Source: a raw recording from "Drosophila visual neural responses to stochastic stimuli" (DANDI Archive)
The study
The authors alter ion channel expression in single neuron types of the fly's motion-detection circuit and ask how the timing of excitatory and inhibitory inputs relates to the speed tuning of motion detection. Direction-selective T4 cells (light edges) receive excitation from Mi1 and Tm3 and inhibition from Mi4 and CT1.

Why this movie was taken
It is one of many recordings of visual responses in single cell types; this one is a control female with no manipulation listed (Mi1_GC6f). The optic lobe of a living fly is imaged by two-photon microscopy (930 nm). Mi1 neurons carry GCaMP6f, brighter when calcium rises. One grey panel; no structure is labelled. Visual stimuli were used in the session, but what was shown during this clip is not stored. The clip is a late excerpt (raw frames 10499-11278 of 11576), 4 raw frames averaged per movie frame, about 0.31 s apart, for 59.69 s, assuming 13 Hz (the series header says 3 Hz, taken as an error). Averaging hides faster changes. Frames appear already motion-corrected, so black margins and jumps can occur; bleaching is uncorrected. Stripes or uniform flicker are probably stray stimulus light. Contrast is fixed; scale is not recorded; orientation may be rotated or mirrored.

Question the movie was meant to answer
Does Mi1 calcium signal change over time during a session with visual stimuli, and if so where and when?

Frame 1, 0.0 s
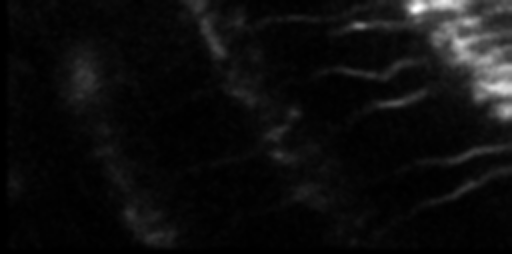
Mi1 neurons repeat once per column across the fly's medulla, each carrying local ON (light-increment) signals toward T4. In other work, each cell receives input in layers M1 and M5 and sends its output to M9-M10 [PMC6845231], where it excites T4 dendrites; its cell body lies in the medulla cortex, outside the layered neuropil [PMC5991427]. Activating L1 lowers Mi1 calcium [PMC6079023]. Light reduces L1's glutamate release, so Mi1 is relieved of inhibition, depolarizes and admits calcium, brightening GCaMP6f. The glutamate-gated chloride channel GluClα is part of this sign inversion, but ON responses survive its loss from Mi1 alone [PMC6845231], so other inhibitory routes share the task.

Here, the Mi1 population shows two faint, patchy bands of arbors and one densely labelled, much brighter zone, with thin neurites running roughly parallel between them. Layers cannot be assigned with confidence. Another recording of this fly shows round labelled bodies just beyond the outlying band; if these are Mi1 cell bodies, that band is probably M1, the inner band M5, and the dense zone is deeper in the medulla.

One frame sets the baseline. Dim bands could mean sparse membrane in focus and the bright zone heavy labelling, so only later changes can reveal responses.

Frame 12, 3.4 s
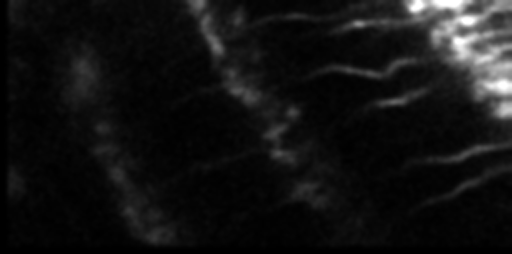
Mi1 calcium probably rises across the imaged population during the first second and then stays high. By 0.9 s the middle of both arbor bands is about 1.8 times as bright as at the start, while the already bright dense zone gains about a third. After a dip at 1.2-1.5 s the signal recovers, and by 3.4 s the inner band's middle has more than doubled.

In another recording of this fly, the same bands rise and fall together about every 5 s, as alternating light and darkness would cause; in other flies Mi1 calcium rises during full-field flashes of that length [PMC6845231]. A light step near the start, relieving L1 inhibition and opening voltage-gated calcium channels, is therefore a plausible cause, though no stimulus record confirms it.

Thin fibres between the bands also become easier to see, and the first frames differ slightly in pattern from the next ones, so slight movement of the brain through the focal plane adds to the rise. No single column stands out, as expected if the whole field brightened.

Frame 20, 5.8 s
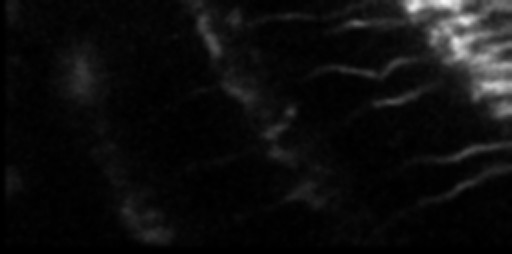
Mi1 calcium probably falls across the arbors, as if the light had been dimmed. The outlying band's middle drops first, losing more than half its signal between 4.3 and 5.2 s and two thirds by 5.8 s. The inner band's middle falls to about half, the dense zone by only about a fifth, and the outlying band's diffuse patch less than its middle.

The bands and fibres keep their pattern while they dim, which favours calcium over displacement. If light dimmed, L1 would release more glutamate, hyperpolarizing Mi1 and closing its calcium channels, while pumps clear the remaining calcium. In another recording of this fly, the same outlying band likewise changes most and the dense zone least when the signal steps down every 10 s.

However, the lowest neurite does not dim, which a fall shared by every part of each cell would not predict. A small focal shift may therefore contribute. The shared timing elsewhere points to a population-wide change, not a single-column response.

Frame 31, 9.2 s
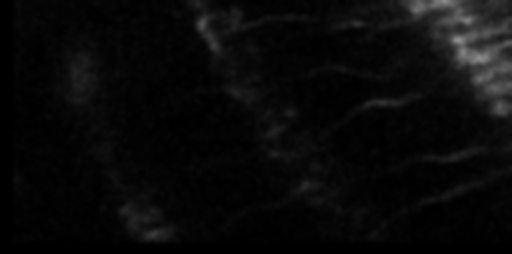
Mi1 arbors stay at their lowered calcium level while the brain begins to move through the focal plane. The population changes slowly until about 8.0 s, with the outlying band's middle staying low. The dense zone then dims strongly by 9.2 s, its near edge thinning and its bright pattern rearranging.

The neurites argue that this second dimming is movement. The kinked fibre loses its bend and the stretch next to the dense zone, while its neighbour becomes visible farther toward the inner arbor band. A fibre reaching that band's upper end also becomes clearer. Falling calcium would dim a neurite without exchanging one length of it for another. Muscle contraction or gut movement can shift a living fly's brain this way, though neither is visible here.

The two dimmings differ: at 4.6-5.8 s the arbors fell most and shapes held, whereas now the dense zone and kinked fibre fall most and the arbors little. This supports calcium for the first and displacement for the second. No column responds separately.

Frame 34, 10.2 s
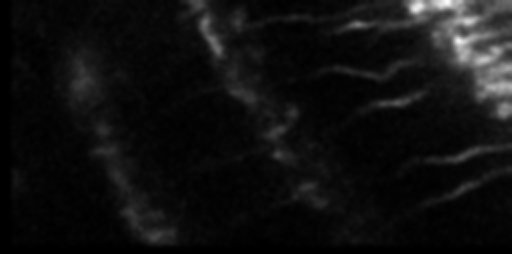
Mi1 calcium probably rises just as the brain moves back toward its earlier focal plane, so two causes brighten the population together. By 9.8 s the outlying band regains its middle beads, and by 10.2 s the dense zone, both bands and most neurites are clearly brighter.

The fibres show the return: the kinked neurite regains its bend and the stretch toward the dense zone, while the lowest long neurite loses its far end toward the inner band. Yet focus alone should restore the arbors only to their level before the excursion. Instead the outlying band's middle reaches nearly three times that level, and about four times its level at 9.2 s, while the dense zone only about regains its 7 s brightness.

This extra gain in arbors is what light-driven relief from L1 inhibition would produce, through depolarization and voltage-gated calcium entry. It comes about 5 s after the arbors dimmed, matching the alternation seen in another recording of this fly. The rise is shared by the band, so no single column responds alone.

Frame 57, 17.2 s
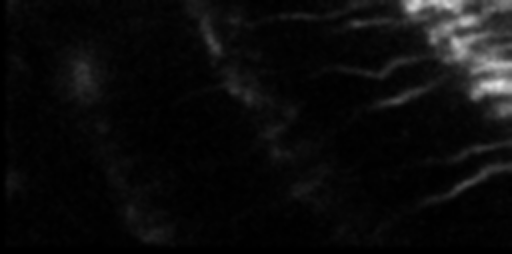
Mi1 calcium probably stays high for about 5 s and then falls sharply, a second time, before the brain moves. Both arbor bands and the dense zone remain bright, with small fluctuations, until 14.8 s.

Between 14.8 and 15.1 s the outlying band's middle loses nearly half its signal, the inner band's middle about a quarter and the dense zone about a seventh. The kinked fibre and the inner band's hooked branch keep their shape. Arbors dimming this way fits calcium extrusion outpacing voltage-gated entry, probably as darkness returns L1 inhibition. It repeats the drop of 4.6 s about 10 s later, with the same ranking of structures.

By 17.2 s movement is clearer: the kinked fibre and its neighbour reach farther toward the dense zone, whose bright strands rearrange, and the lowest neurite is bright while the one above fades. The hooked branch and the outlying band's middle are nearly lost, so the deepest dimming mixes both causes. No column responds separately.

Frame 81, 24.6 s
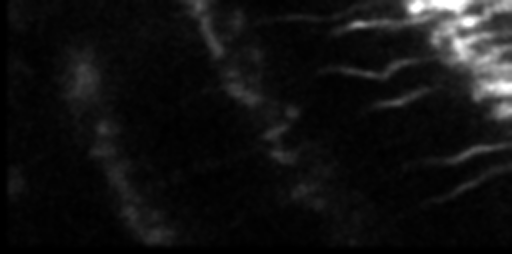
The brain probably completes a second excursion through the focal plane, and Mi1 calcium rises again as it returns. At 18.2-18.5 s the dense zone loses its near edge, and the kinked fibre loses its bend and the stretch beside that zone, much as at 9.2 s.

Both recover over the next two seconds. Between 19.4 and 19.7 s the outlying band's middle nearly doubles, and by 20.9 s it is about three times as bright as before the excursion, when shapes were still largely intact. A return of focus alone would not exceed that earlier level. The rise comes about 10 s after the previous one and 5 s after the 15.1 s drop, as expected if light and dark alternate and L1 inhibition is lifted again.

From 20.9 s the arbors and dense zone stay high, apart from a brief dip at 24.0-24.3 s that accompanies a lateral jolt of the tissue. The inner band reaches only about two thirds of its level at 11-13 s, while the lowest neurite fades, so the earlier plane is probably not fully restored. No column responds alone.

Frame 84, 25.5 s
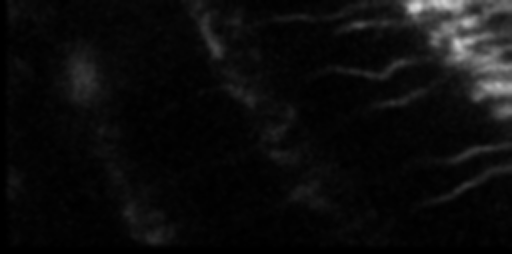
Mi1 calcium probably falls for a third time, again about 10 s after the previous drop. The outlying band's middle starts to dim at 24.9 s and has lost about two thirds of its signal by 25.2 s, when the inner band's hooked branch has faded and its middle has lost nearly half. The dense zone holds at 24.9 s, drops at 25.2 s and is about a third dimmer by 25.5 s.

The dense zone dims with its strand pattern largely intact, and the kinked fibre keeps its bend. That is what calcium extrusion outpacing voltage-gated entry would produce, probably under renewed L1 inhibition as light dims. The drops near 4.6, 15.1 and 25.2 s share timing, order and ranking, which random movement would hardly reproduce.

Some displacement is likely as well: the kinked fibre's neighbour becomes traceable farther toward the dense zone, the lowest neurite does not dim, and the outlying band's diffuse patch largely persists. No column dims independently.

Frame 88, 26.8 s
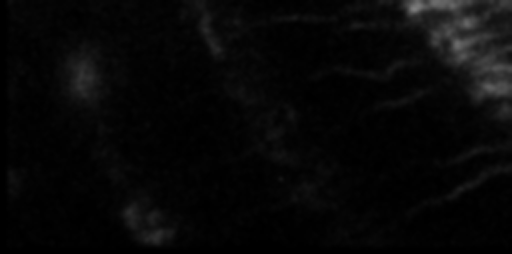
The Mi1 population probably moves abruptly out of the focal plane, on top of its already lowered calcium. Through 26.5 s the dense zone and arbor bands decline slowly, and the kinked fibre can be followed closer to the dense zone. By 26.8 s the dense zone has lost about 40% of its brightness within one frame, the inner band's middle is nearly gone and most neurites have weakened by half or more, including the lowest one, which had resisted the preceding drop.

The outlying band behaves differently: its lower end and its diffuse patch hold their brightness. A calcium fall shared by whole cells would not spare these parts, and a drop this large within 0.3 s in fibres and dense zone together is more easily explained by displacement. It also differs from the drop at 24.9-25.2 s, when arbors fell first and the lowest neurite held. Calcium extrusion may continue underneath, but this step does not require it.

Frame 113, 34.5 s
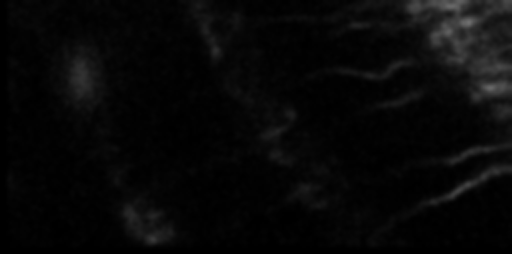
The Mi1 population probably stays near the far point of its third excursion through the focal plane for several seconds, then drifts part of the way back. The dense zone is at its dimmest from about 27.4 to 31 s, while the outlying band's lower end and diffuse patch stay distinct.

Recovery is staggered. The two lowest neurites brighten from 29.2 s and are strong by 32.0 s. The kinked fibre gains from about 32 s, the lower dense zone brightens before its near edge, and the hooked branch is clear again only by about 34 s. Tilted tissue re-entering focus would produce this order, whereas a shared rise in calcium should lift arbors and fibres together. The dense zone recedes again from 33.8 to 34.5 s, so the return is unsteady.

At 29.5-29.8 s the hooked branch briefly doubles, with smaller gains in the dense zone and patch. This could be a short calcium rise or a brief return of focus. A five-second response like the earlier ones cannot be read, because the outlying band's middle stays out of view throughout.

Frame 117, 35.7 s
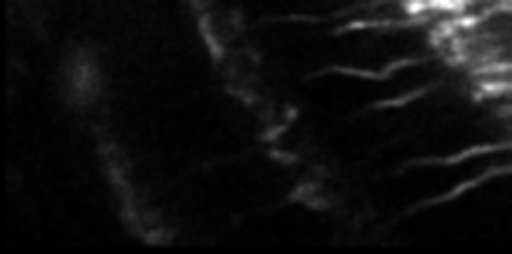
The Mi1 population probably completes its return to the earlier focal plane, ending the third excursion. After little change at 34.8 s, the dense zone, inner band and upper neurites brighten progressively, most strongly between 35.4 and 35.7 s.

The outlying band shows the movement best. Its missing middle arbors return from 35.4 s and form a continuous strip by 35.7 s, while its broad lower end narrows and its diffuse patch hardly changes. Thin fibres between the bands also come into view, and the lowest neurite gains little. This exchange of membrane fits an incomplete return until now.

The kinked fibre and the dense zone's strands brighten greatly with little change in shape, so a calcium rise across many Mi1 cells could contribute. Its timing argues against light onset, however: earlier arbor rises came near 10 and 20 s and falls near 5, 15 and 25 s, so if that alternation continued, darkness would be expected here. Arbors and neurites rise together, and no single-column ON response is shown.

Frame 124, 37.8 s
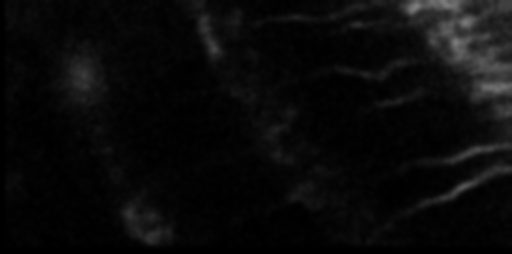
The Mi1 population probably leaves the earlier focal plane for a fourth time, less than a second after its arbors were fully back in view. Dense zone, fibres and inner band stay strong until 36.3 s. By 36.9 s the outlying band has lost its middle arbors and the inner band has faded, while the dense zone remains bright; it then dims progressively to 37.8 s.

Arbors dimming first could mean calcium clears fastest from thin processes with a large surface for pumps, perhaps as L1 inhibition returns. The kinked fibre also keeps its bend as it weakens.

Yet the outlying band's lower end broadens into the patch seen during the third excursion, and the lowest neurite stays bright. By 37.8 s the inner band's upper end partly recovers, and the fibre leading there gains as its beaded neighbour fades. Such exchange favours tilted tissue shifting, with any calcium fall superimposed. No column responds alone.

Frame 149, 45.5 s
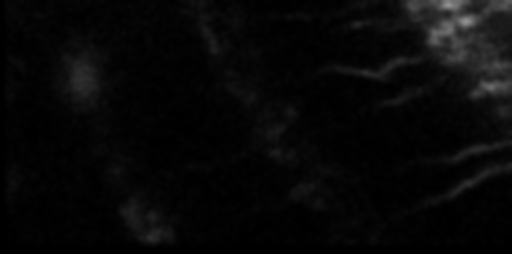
The Mi1 population probably reaches the far point of its fourth excursion and then hovers in a shifted focal plane instead of returning fully. By 39.1-39.4 s the dense zone, kinked fibre and lower neurites have all dimmed. The dense zone and kinked fibre then recover in bursts: they brighten at 40.0 s, fall back at 40.6 s, are strong again at 41.2-41.8 s, fade at 42.2-42.5 s and return from 43.1 s. The lowest neurites stay weak until about 43 s.

This order reverses that of the third excursion, where the lowest neurites recovered first. The tissue may therefore be taking a different path, so my earlier idea of tilted tissue re-entering focus in a set order is too simple. Bursts little more than a second apart also point to repeated small movements rather than a sustained calcium response.

The outlying band's middle stays missing throughout, and the inner band's upper end remains weak while its hooked branch returns at 43.7 s, so calcium in the arbors cannot be followed here. By 45.5 s arbors and fibres weaken slightly again, with no isolated column response.

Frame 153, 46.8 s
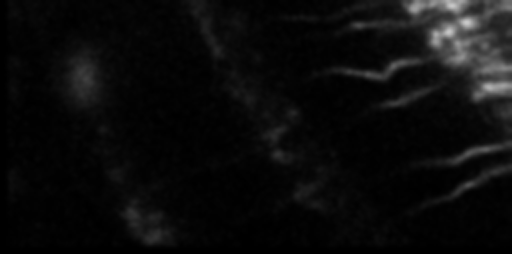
The imaged part of the brain probably resumes its return toward the earlier focal plane, with a Mi1 calcium rise possibly added. The dense zone and the kinked fibre brighten stepwise from 45.8 s, and by 46.8 s the kinked fibre's neighbour and the fibre nearest the upper edge are also much stronger.

The dense zone sharpens as it brightens: its blurred mass resolves into a bright rim around a darker centre and separate parallel strands. Calcium entry would scale brightness without resolving new detail, so membrane is re-entering focus or moving less during each averaged frame. The inner band's hooked branch sharpens and a few middle beads of the outlying band faintly reappear, while the two lowest neurites brighten too.

Light-driven depolarization could add to the gain in the fibres, which keep their shape. However, the arbors, which changed most when calcium probably rose earlier, gain less here than the fibres, and no column responds alone.

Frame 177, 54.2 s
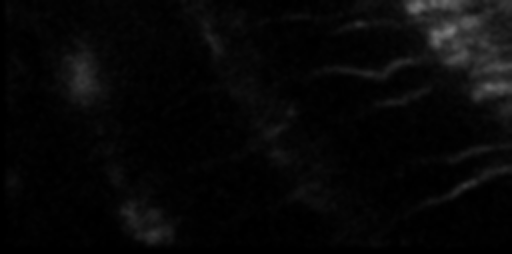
The Mi1 population probably passes briefly back through the earlier focal plane, then leaves it again, and a calcium rise may help lift the arbors. By 49.2 s the dense zone, kinked fibre and its neighbour weaken, while the lowest neurites persist. Between 49.5 and 50.2 s both arbor bands brighten more than twofold.

The inner band gains far more than the kinked fibre, as calcium entry concentrated in arbors could produce, and the onset lies on the ten-second rhythm of the arbor rises near 10 and 20 s. Light-driven relief from L1 inhibition is therefore possible. But the outlying band also refills into a strip, and a fibre between the bands sharpens, much as at 35.7 s, so returning membrane explains part of the gain. The arbors stay bright for only about 1.5 s, not the earlier five.

From 51.4 s the arbors fade, and by 54.2 s the dense zone keeps much of its 46.8 s pattern at clearly lower brightness. Calcium extrusion could contribute, but the outlying band's patch and lower end hold up better than the rest, so displacement does too. No column responds alone.

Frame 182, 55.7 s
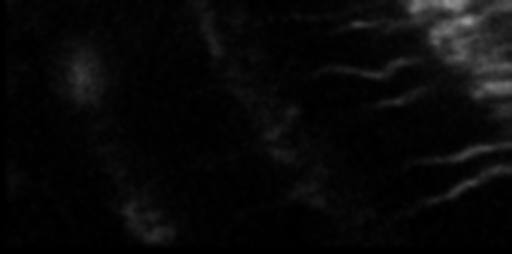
The Mi1 population probably drifts farther from the earlier focal plane, then shifts partway back in a single step, though a fast calcium rise could add to that step. The dense zone and kinked fibre dim by 54.8 s and stay low through 55.4 s. By 55.7 s the dense zone and the fibres beside it brighten abruptly.

GCaMP6f rises faster than it decays, so calcium entry through voltage-gated channels could produce a jump within 0.3 s, and most fibres keep their course. However, the gain is uneven: the neurite above the lowest one exceeds its 54.2 s brightness and becomes traceable farther toward the inner band, while the kinked fibre roughly regains its former level. The inner band gains modestly, and the outlying band's patch and lower end hardly change. Light-driven depolarization should reach the arbors of these cells too, so uneven return of membrane to focus fits better. No single-column ON response is shown.

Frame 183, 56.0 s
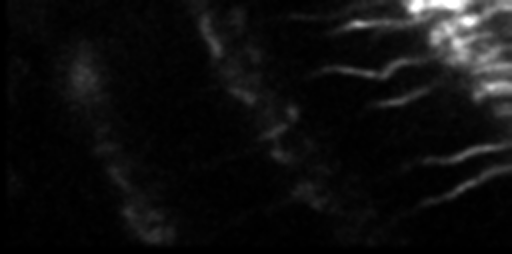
The Mi1 population probably completes its return to the earlier focal plane, so the partial step at 55.7 s now looks like the start of one rapid movement. Within 0.3 s the blurred dense zone resolves into separate strands, bright spots and darker gaps, and the kinked fibre and its neighbour sharpen. The inner band regains its hooked branch and upper end, and beads reappear along the middle of the outlying band, which nearly triples in brightness while its diffuse patch gains only slightly.

Calcium entry would brighten membrane already in view, but would not resolve blurred strands or restore one part of a band while sparing its neighbour.

A shared calcium rise may still add to the gain, since arbors and fibres brighten together. Light onset is not a likely trigger, because the rhythm of the first 25 s would place this moment in a dark half-cycle. The lower two neurites gain less than the kinked fibre, and no single column responds alone.

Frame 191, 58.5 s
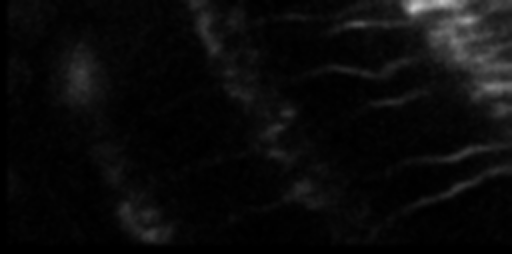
The Mi1 population probably leaves the earlier focal plane again within about a second of returning, and falling calcium may deepen the dimming. At 56.3 s the return peaks: the dense zone and fibres are brightest and the outlying band refills into a strip. By 57.2 s that band has lost about two thirds of its middle signal and the kinked fibre has weakened, while the dense zone keeps much of its pattern and the inner band's hooked branch is still clear at 57.5 s. A second decline follows, and by 58.5 s the dense zone has blurred and its near edge has faded.

Calcium extrusion outpacing entry, perhaps under renewed L1 inhibition, could contribute, because arbors fall before fibres, from 58.2 s even the two lowest neurites dim, and the fibres largely keep their course. Yet the outlying band's diffuse patch and lower end stay about as bright while its middle disappears between them. Calcium loss alone explains neither this difference nor the blurring. No column responds alone.

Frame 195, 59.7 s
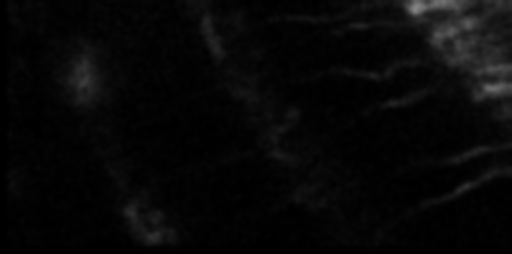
The Mi1 population probably keeps drifting away from the earlier focal plane until the clip ends, with falling calcium possibly adding to the dimming. The dense zone, inner band and fibres weaken gradually from 58.8 s, and by 59.7 s the hooked branch is barely visible. Pumps clearing calcium faster than voltage-gated channels admit it could dim arbors and fibres together like this.

However, the outlying band's diffuse patch holds and its lower end fades less than the rest. In the dense zone one strand remains bright and a darker centre emerges within the fading mass. Shifting membrane explains this unevenness better.

Across the clip, two processes shape the Mi1 signal. In the first 25 s the arbors alternate between high and low about every 5 s, with shapes largely kept at each drop, which is most probably a calcium response shared by the population. From 26.8 s focal shifts dominate and hide any such rhythm. Alternating light and dark is the likely driver of the early response, but without stimulus timing this remains an inference, and no isolated column response is shown.

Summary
Mi1 neurons repeat once per column in the fly's medulla and carry ON signals to T4. From other work, L1 activity lowers Mi1 calcium [PMC6079023], and light relieves this inhibition. Mi1 then depolarizes, voltage-gated channels admit calcium and GCaMP6f brightens; pumps later clear the calcium. GluClα takes part, but loss from Mi1 alone spares ON responses [PMC6845231].

Here, the arbors first alternate. They are high from about 0.9 to 4.3 s, 10.2 to 14.8 s and 20.9 to 24.6 s, and low between. At each drop (near 4.6-5.2, 15.1 and 25.2 s) the outlying band's middle loses more than half its signal, the inner band about a quarter to a half and the dense zone less, with shapes largely kept. This is probably a population calcium response.

Focal movement is superimposed. At 9.2 and 18.5 s the kinked fibre loses its bend and the dense zone rearranges. From 26.8 s larger excursions dominate, with low points near 28, 39 and 55 s and returns near 35.7, 46.8, 50.2 and 56.0 s. The signal is falling again at 59.7 s. No column responds alone.

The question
Mi1 calcium probably does change over time, in both arbor bands and less in the dense zone, during the first 25 s: up near 0, 10 and 20 s, down near 5, 15 and 25 s. Evidence for calcium is that the arbors change most, shapes hold at the drops, and the rises near 10 and 20 s take the outlying band to about three times its level before the movement that preceded them. Another recording of this fly shows the same ten-second cycle in the same bands, close to the same phase if both recordings started their stimulus alike. Evidence against calcium alone is that the lowest neurite does not dim at the drops. After 26.8 s calcium cannot be separated from movement. The rise at 50.2 s fits the rhythm but lasts only about 1.5 s; those at 35.7 and 56.0 s fall in the expected dark half. No change can be tied to light without stimulus timing.

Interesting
1. The five-second alternation resembles the 5 s full-field flashes to which Mi1 responds in other work [PMC6845231]. Confidence is moderate to high that calcium alternates, and moderate that flashes drive it; brain movement locked to the stimulus is the main alternative. Stimulus timing and a calcium-insensitive red marker in Mi1 would decide.

2. The outlying band's patch dims somewhat with the arbors in the first 25 s, yet it and the band's lower end hold when the middle vanishes later (26.8, 34.5, 58.5 s). The layer is probably tilted or curved, so parts leave focus at different times; the patch could be an out-of-focus cell body. Confidence is moderate. Fast volume imaging with the red marker would test both.

3. Parts of the dense zone show bright rims around darker centres (46.8 s). Round bodies beyond the outlying band in another recording suggest that the medulla cortex lies there, making arbors around unlabelled processes more likely than cell bodies in the dense zone. Confidence is low. A nuclear marker and a z-stack would identify them.

